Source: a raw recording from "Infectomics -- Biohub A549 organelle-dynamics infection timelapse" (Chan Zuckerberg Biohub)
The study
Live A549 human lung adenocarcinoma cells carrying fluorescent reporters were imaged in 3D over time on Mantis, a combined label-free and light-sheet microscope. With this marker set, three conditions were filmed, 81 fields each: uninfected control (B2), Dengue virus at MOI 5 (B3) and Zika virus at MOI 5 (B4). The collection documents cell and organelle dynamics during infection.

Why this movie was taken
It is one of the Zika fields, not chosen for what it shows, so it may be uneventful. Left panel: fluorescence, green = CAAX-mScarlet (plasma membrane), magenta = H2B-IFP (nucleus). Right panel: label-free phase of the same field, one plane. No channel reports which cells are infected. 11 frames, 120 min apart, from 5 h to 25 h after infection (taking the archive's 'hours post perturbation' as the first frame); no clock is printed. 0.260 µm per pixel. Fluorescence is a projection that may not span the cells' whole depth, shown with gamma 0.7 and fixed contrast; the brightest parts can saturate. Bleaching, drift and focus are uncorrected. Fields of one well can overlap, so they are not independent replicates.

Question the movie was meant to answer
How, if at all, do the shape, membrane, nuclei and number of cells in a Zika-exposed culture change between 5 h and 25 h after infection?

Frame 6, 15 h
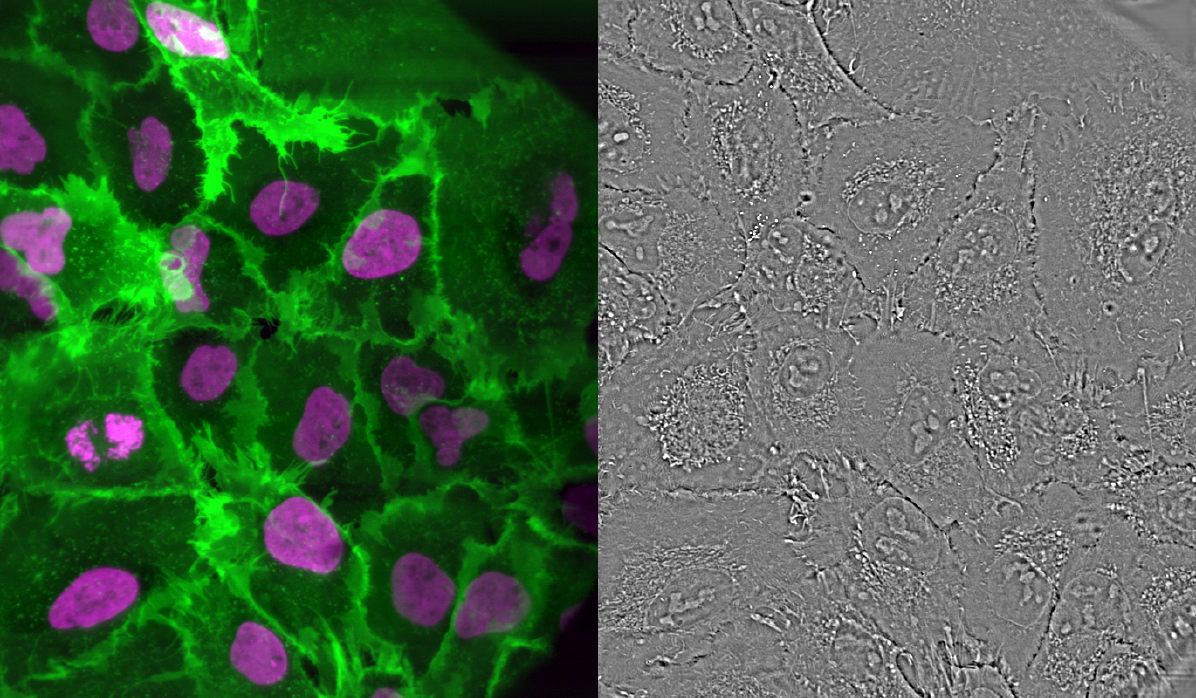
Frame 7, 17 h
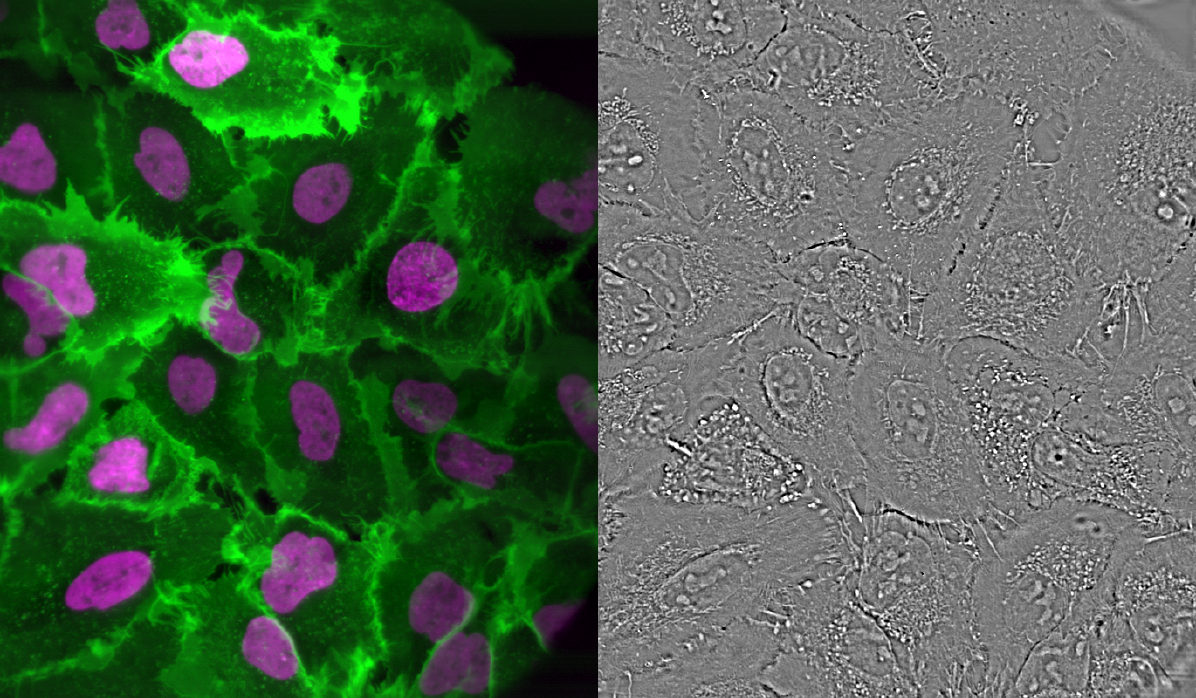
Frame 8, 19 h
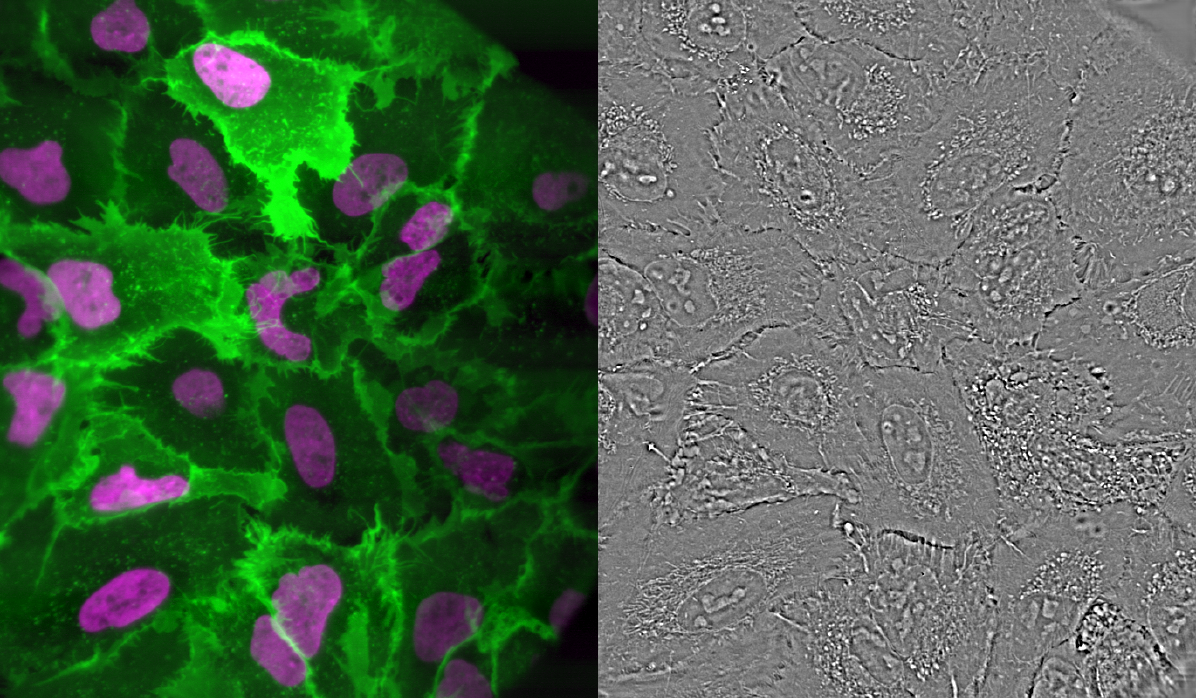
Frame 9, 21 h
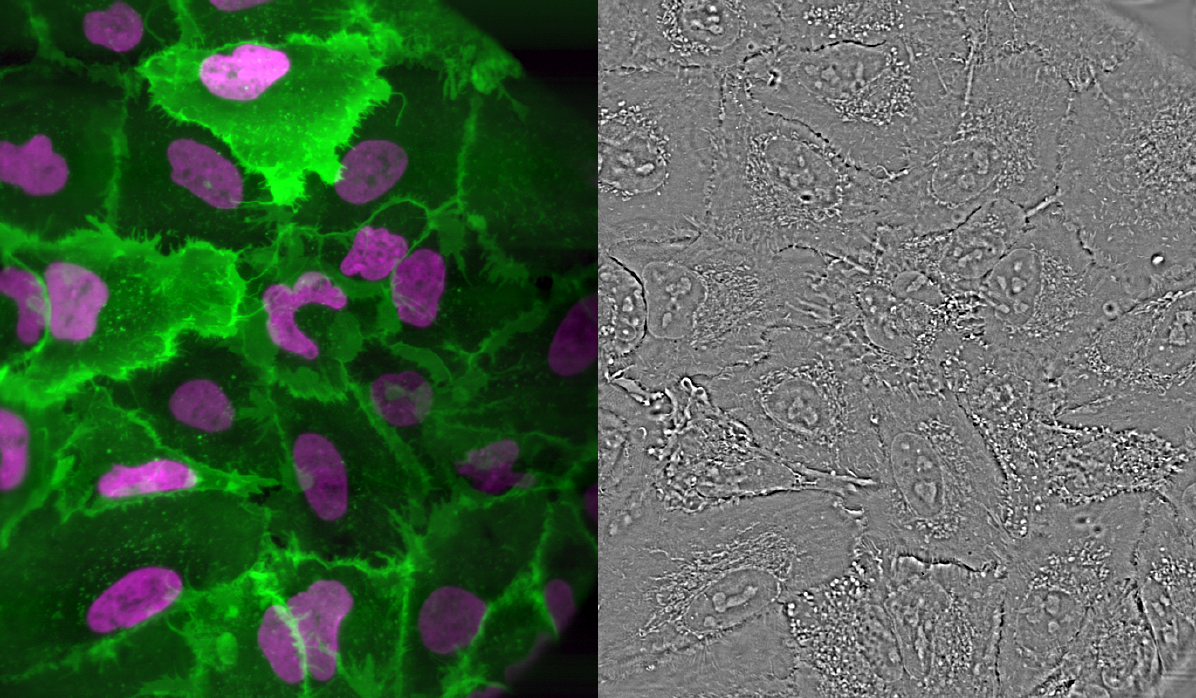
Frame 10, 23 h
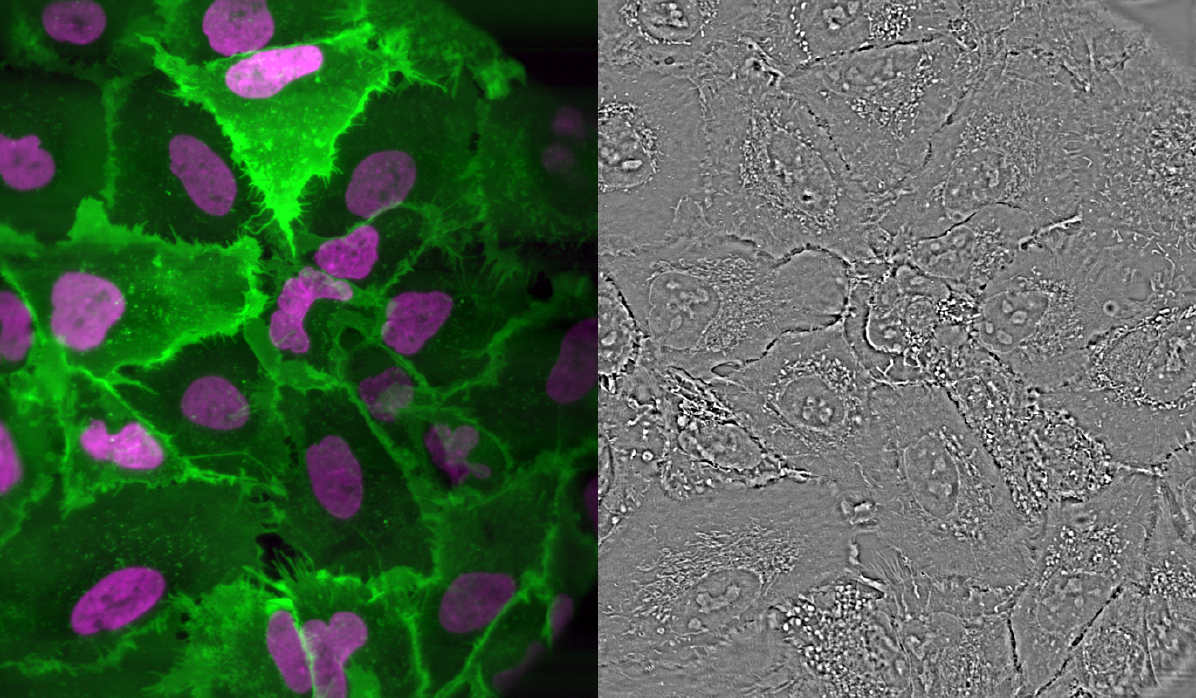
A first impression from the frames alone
One nucleus passes through waist, dumbbell, horseshoe and scalloped arch without fragmenting. Seen: the nucleus is waisted at 15 h, a dumbbell at 17 h, a horseshoe at 19-21 h and a thicker, scalloped arch at 23-25 h, with continuous, unevenly condensed H2B. Its concave side surrounds a cytoplasmic pocket, and the shape outlasts the membrane folds that first crossed it, so an overlying cell is not a sufficient cause. Inference: it probably descends from the 13 h division. Candidate causes are faulty nuclear re-formation, a centrosome-centred pulling force, a weak lamina, or a mass in the pocket. Flaviviruses are known to build ER-derived compartments beside the nucleus, but nothing here labels one.

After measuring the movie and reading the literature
A newborn cell's nucleus folds into a horseshoe
In a Zika-exposed culture, one of two misshapen nuclei that appear to come from a single cell division folds over several hours into a horseshoe around a granular patch of cytoplasm, while its presumed sister mostly recovers; oddly shaped nuclei also occur in uninfected cells, and the cause, viral or not, is untested.

No channel labels virus, centrosome, Golgi or lamina, and the full-depth stack was unavailable, so every mechanism below is untested.

The nucleus is real and its shapes were described correctly. One H2B body, in six of six frames, is waisted at 15 h, a dumbbell at 17 h, a horseshoe at 19-21 h and a scalloped arch at 23-25 h. Phase and H2B outlines coincide, making two overlapping nuclei or a projection artefact unlikely. Solidity falls from 0.88 to 0.70; the oval nucleus below stays at 0.96-0.98. It neither saturates nor fragments.

Its history narrows the cause. At 13 h the parent appears as two rounded cells joined end to end, and at 15 h a waisted nucleus sits in the place of each. The left one, not mentioned by the first reader, becomes a dumbbell with a stalked knob and then relaxes to a shallow bean. Two of two misshapen presumed sisters suggest mitotic exit as the start, although the 2 h gap leaves lineage inferred. What is peculiar is that one deepens until 21 h while the other recovers.

The pocket is not empty: phase shows granular material from 17 h, compatible with an organelle cluster or a viral compartment. Membrane lobes still overlap the nuclear rim at 21-25 h, so overlying cells are not excluded.

Uninfected cells show the components separately. Daughters in one of three control fields keep lobed nuclei for hours; in another, one oval nucleus becomes C-shaped before prophase, without having just divided. Other control daughters look oval. No control nucleus seen was as deep as the target; one nucleus in another Zika field was similar.

In shuffled crops, nuclei with one dominant concavity were 1/38 in Zika and 5/43 in control at 7 h, but 9/32 and 1/43 at 25 h. Against this, there is one well per condition, cells recur, I had seen the movies, the automatic measure shifts only slightly, and lobed nuclei were no commoner in Zika late (5/66 v 9/83).

My explanation is a mitotic-exit shape defect followed by wrapping around an organelle mass (about 55%). The nearest known work, TPX2 excess giving doughnut-shaped daughters, makes this a known kind. A viral contribution stays at about 25%: Zika vesicles gather beside the nucleus in about 80% of infected A549 cells by 24 h, but the passages I read do not report bending. The record has no paper.

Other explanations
1) Zika replication compartment or aggresome indenting the nucleus (about 25% as a necessary contributor; untestable here). For: ZIKV vesicles cluster asymmetrically in about 80% of infected A549 cells by 24 h; granular pocket; hand-scored late rise. Against: waist already present in both presumed daughters, one relaxes; control C nucleus; automatic measure shows only a slight shift; infection of this cell unknown; one well per condition.
2) Squeezing by the bright left cell or overlying lamellae (about 12% as main cause, plausible contributor). For: covers the waist at 15-17 h, folds cross the nucleus to 19 h, lobes overlap the rim at 21-25 h. Against: concavity faces away from that cell and persists after its bright folds withdraw.
3) Unequal chromosome segregation. Projected H2B sum is 1.5-2.2 times the sister's, but the sister is under a neighbour and cut by the frame edge, and projection depth is partial: cannot tell.
4) Two overlapping nuclei or a projection artefact (under 5%): outlines agree and chromatin looks continuous; full stack not seen.
5) Apoptosis (under 5%): no fragmentation or collapse like the dying cells of field_B_4_003005.

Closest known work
Nearest, PMC7072206 (passages opened): excess TPX2 leaves stable microtubules in telophase and gives daughters doughnut-shaped nuclei, with Golgi as a physical obstacle. Same: shape defect from mitotic exit around a centrosome/Golgi-side body. Differs: non-transformed cells, ring instead of open arch, no virus, TPX2 not measured here. Left as new: a single live record of one presumed sister deepening to a horseshoe while the other relaxes, in a Zika-exposed culture.
PMC4350100 (passages opened): YB-1 knockdown gives lobulated G1 nuclei through misplaced microtubules. Differs: knockdown, HeLa.
PMC13288479 (passages opened): WNV and ZIKV replication vesicles cluster at the MTOC in A549 as aggresome-like bodies. Same cell line, virus and time; no nuclear-shape result in the passages returned.
PMC10754076 (passages opened): live ZIKV ER compartments converge beside the nucleus; no nuclear-shape result in the passages returned.
PMC5915449 (passages opened): perinuclear ZIKV factories in Vero cells; same limit.
PMC13517270 (searched within): NS3-driven compartment; no match for indentation, kidney or concavity words.
PMC3447744 (abstract only, not opened): cytomegalovirus gives kidney-shaped nuclei around its assembly compartment; different virus, same geometry.

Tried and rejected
Automatic low-solidity detection mixed touching nuclei, mitoses and dying cells; not used for rates. Concavity depth sees the target clearly (0.53) but shows only a slight late shift (medians at 21-25 h 0.050-0.070 Zika v 0.036-0.050 control; depth >0.10 in 31-32% v 23-28%; depth >0.20 in 9, 1, 7 nuclei v 8, 3, 4), and it includes merged nuclei. A check crashed; repeated as a check. The 23 h target measurement is a merge and was discarded. Integrated H2B as DNA content was rejected (partial depth, overlap); the parent at 11 h measured about the same as one daughter at 15 h (1256 v 1143), which shows it is not a faithful DNA measure. Lobed nuclei were not more frequent in Zika late: 5/66 v 9/83 at 21 and 25 h, 3/31 v 6/48 at 23 h; at 7 h 5/38 v 3/43.

